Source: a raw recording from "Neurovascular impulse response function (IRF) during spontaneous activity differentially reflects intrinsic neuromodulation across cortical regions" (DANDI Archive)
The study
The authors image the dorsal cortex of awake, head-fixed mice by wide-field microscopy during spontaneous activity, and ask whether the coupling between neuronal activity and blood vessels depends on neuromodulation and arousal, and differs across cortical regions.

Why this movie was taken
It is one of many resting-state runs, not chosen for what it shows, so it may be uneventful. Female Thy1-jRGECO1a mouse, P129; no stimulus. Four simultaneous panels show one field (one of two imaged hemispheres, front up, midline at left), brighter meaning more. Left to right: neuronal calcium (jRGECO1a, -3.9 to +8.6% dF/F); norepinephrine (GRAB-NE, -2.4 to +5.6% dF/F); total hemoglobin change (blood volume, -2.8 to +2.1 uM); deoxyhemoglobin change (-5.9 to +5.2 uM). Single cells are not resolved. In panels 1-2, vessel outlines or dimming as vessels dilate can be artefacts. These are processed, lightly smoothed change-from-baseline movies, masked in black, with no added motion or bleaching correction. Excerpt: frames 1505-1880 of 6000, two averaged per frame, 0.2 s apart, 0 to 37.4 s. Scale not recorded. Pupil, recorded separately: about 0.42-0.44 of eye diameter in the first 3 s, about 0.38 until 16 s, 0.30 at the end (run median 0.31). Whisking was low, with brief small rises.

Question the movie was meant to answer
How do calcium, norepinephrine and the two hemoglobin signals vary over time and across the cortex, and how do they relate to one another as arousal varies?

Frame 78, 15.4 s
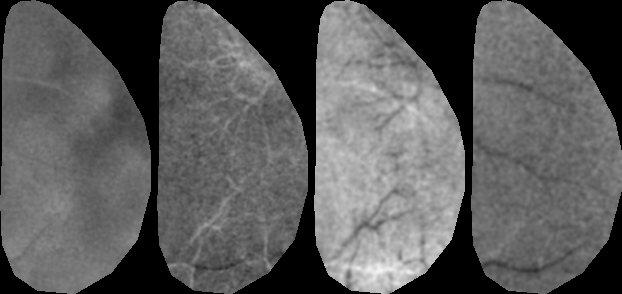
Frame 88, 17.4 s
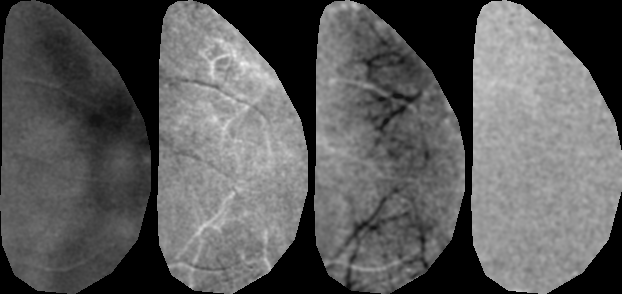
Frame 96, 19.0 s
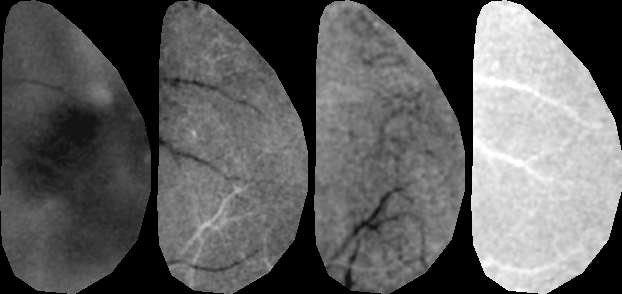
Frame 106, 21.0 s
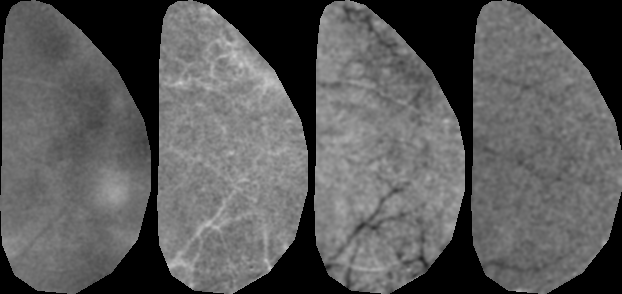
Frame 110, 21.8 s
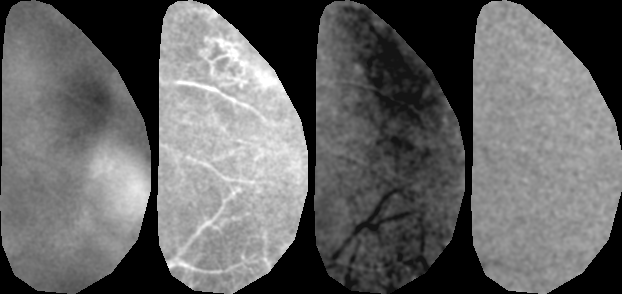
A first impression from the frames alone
Strong bursts in the same lateral territory draw little blood early and clear filling late. Seen: lateral neurons fire strongly at 11.6 s with only a modest volume rise, and at 21.8 s while volume falls across frontolateral cortex and arteries stay narrowed at 22.4 s. After the bursts at 32.0 and 33.0 s, lateral tissue is better filled at 33.0-35.2 s than the rest. GRAB-NE is high at 21.8 s and low at 33 s, and the pupil narrows over the excerpt. Established: norepinephrine can constrict cortical arterioles. Inference: coupling within one region may strengthen as noradrenergic tone falls. This is closer to the study question than comparing regions, because the tissue is the same. Simple addition of a shared constriction, with unchanged local coupling, is the main alternative.

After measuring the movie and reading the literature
Local blood response similar; a shared swing adds
Early and late bursts of activity in the side of the mouse cortex seem to draw different amounts of blood mainly because a cortex-wide swing in blood volume is added on top; with that swing removed, we found no consistent sign in six short excerpts that the noradrenaline signal changes the local response, although a modest change cannot be ruled out.

Two tests that the claim needs could not be run: many size-matched bursts across whole runs, and adrenergic block. What follows is from six excerpts, about three mice.

The lateral cortex fires strong, brief bursts. The first reader thought that the same territory drew little blood early and more late, as noradrenergic tone fell. The raw contrast is there: blood volume in the active area changed by +0.65 uM after 11.6 s, -0.10 at 21.8 s and about +1.05 after 32.0 and 33.0 s.

Much of it is shared with the rest of the cortex, which fell about 1.2 uM around 21.8 s and rose about 0.4 uM at 32-33 s. Above that reference the local rises were 0.61, 0.29, 0.54 and 0.55 uM. The smallest goes with the smallest local calcium integral. The first burst came at low GRAB-NE (0.54%), like the last (0.28%); only 21.8 s is clearly high (3.33%). Thus the four bursts do not sort by norepinephrine.

A direct test used one calcium impulse response, the shared swing and a calcium-by-NE term. In 0 of 6 movies did the lateral interaction exclude zero; it was negative, as the claim predicts, in 2 of 6, and pooled to +0.03 +/- 0.05. Adding it worsened cross-validated error in 5 of 6. Patch-based lateral values were -0.11 to +0.08. At 26.6 s, with mean NE 2.4%, a frontolateral focus drew 1.24 uM while medial cortex lost blood.

Several measurements lean the other way. The late bursts were filled more than predicted, by 0.11 uM, the 95th percentile of equal windows. Whole-cortex gain in this movie was lower at high NE (-0.29, p 0.04), weakening to p 0.30 without the first 7 s; the same mouse's other run showed the reverse. Local event gain was lower at high NE in 4 of 6 movies, and in 5 of 6 for lateral patches, mostly slightly. Smoothed-NE results changed sign with the start time. Power was limited: a planted 40% change was found 48% of the time here, 72-100% elsewhere. A modest late increase, perhaps from the paired bursts, stays open.

GRAB-NE and blood volume are opposed in all six movies, so constriction and residual blood contamination cannot be separated. The cause of the shared swing is inferred, not shown.

Local and pupil-linked global components are known to sum in awake mouse visual cortex (PMC4922613), and the source abstract says calcium plus NE predicts haemodynamics where calcium alone fails. I could not read the source paper. The finding is ordinary: a real raw difference, best explained by addition.

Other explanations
1. Local coupling weakens as NE rises (the first reader's reading; about 12%). For: points a-e above. Against: lateral interaction not consistent in sign, 0 of 6 significant, pooled +0.03 +/- 0.05; opposite whole-cortex sign in the same mouse's other run.
2. Burst size, duration or repetition (about 25% as a contributor to the late surplus): 11.6 s is one long burst, 32.0 and 33.0 s a close pair. For: late residual at the 95th percentile, lower HbT per calcium for the long burst. Against: n = 4-5 bursts with overlapping windows; not testable here.
3. Slow pupil-linked or vascular drift independent of NE (about 15%). For: pupil and late residual. Against: pupil interaction p 0.34-0.59; one slow trend in one clip cannot be separated from time.
4. GRAB-NE partly reads blood (incomplete haemodynamic correction). For: regional r -0.57 to -0.76 in 6 of 6. Against: weak vessel-scale correlation, and true constriction predicts the same sign. Unresolved; it limits every NE test here, including the null.
Rivals 2-4 can act together with the additive account, so the figures do not sum to 100%.

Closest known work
Nearest opened: PMC4922613 (passages read). Awake mouse visual cortex haemodynamics are the sum of a local, stimulus-driven component and a global component that correlates with pupil; noradrenergic input is suggested and multiplicative interaction is left open. Same: additive local plus global. Differs: stimulus-driven, visual cortex, no calcium or NE sensor. Left as new here: only a weak, underpowered null on a calcium x NE interaction in lateral cortex.
PMC11177117 (passages read): similar four-colour imaging with jRGECO1a and GRAB-ACh; describes haemodynamic modulation of fluorescence. Differs: methods paper, acetylcholine.
PMC7758068 (search abstract; passages): coupling and blood-volume coherence depend on sleep and arousal. Differs: no NE sensor.
The source abstract is closest overall.

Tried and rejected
Early/late as high/low NE: rejected, 11.6 s has GRAB-NE 0.54%.
Main-movie all-patch NE interaction (-0.29, p 0.04): not kept; depends on the first seconds, disappears with HbT-regressed GRAB and reverses in the same mouse's second run. HbT regression could also remove true NE, so this is not decisive.
HbT-regressed GRAB gave a positive interaction in other5 (+0.26, p 0.00 of shifts): not kept, one movie.
First 21.8 s window missed the burst and gave an empty mask; redone.
Patch events: raw gain lower at high NE in 6 of 6; local gain lower in 4 of 6; episode rank correlations significant only for raw gain in 2 movies, none for local.
Saturation, floor and vessel-scale contamination checked.
Processing: the masked, smoothed, contrast-limited 8-bit excerpt with two or three frames averaged cannot by itself create the slow shared swing, seen in HbT and HbR; but the choice of a 37 s excerpt confounds burst order with pupil and time, and the area-minus-reference subtraction can mix regional constriction into the local response. The authors' baseline and haemodynamic correction could shape GRAB-NE; raw data not available here.

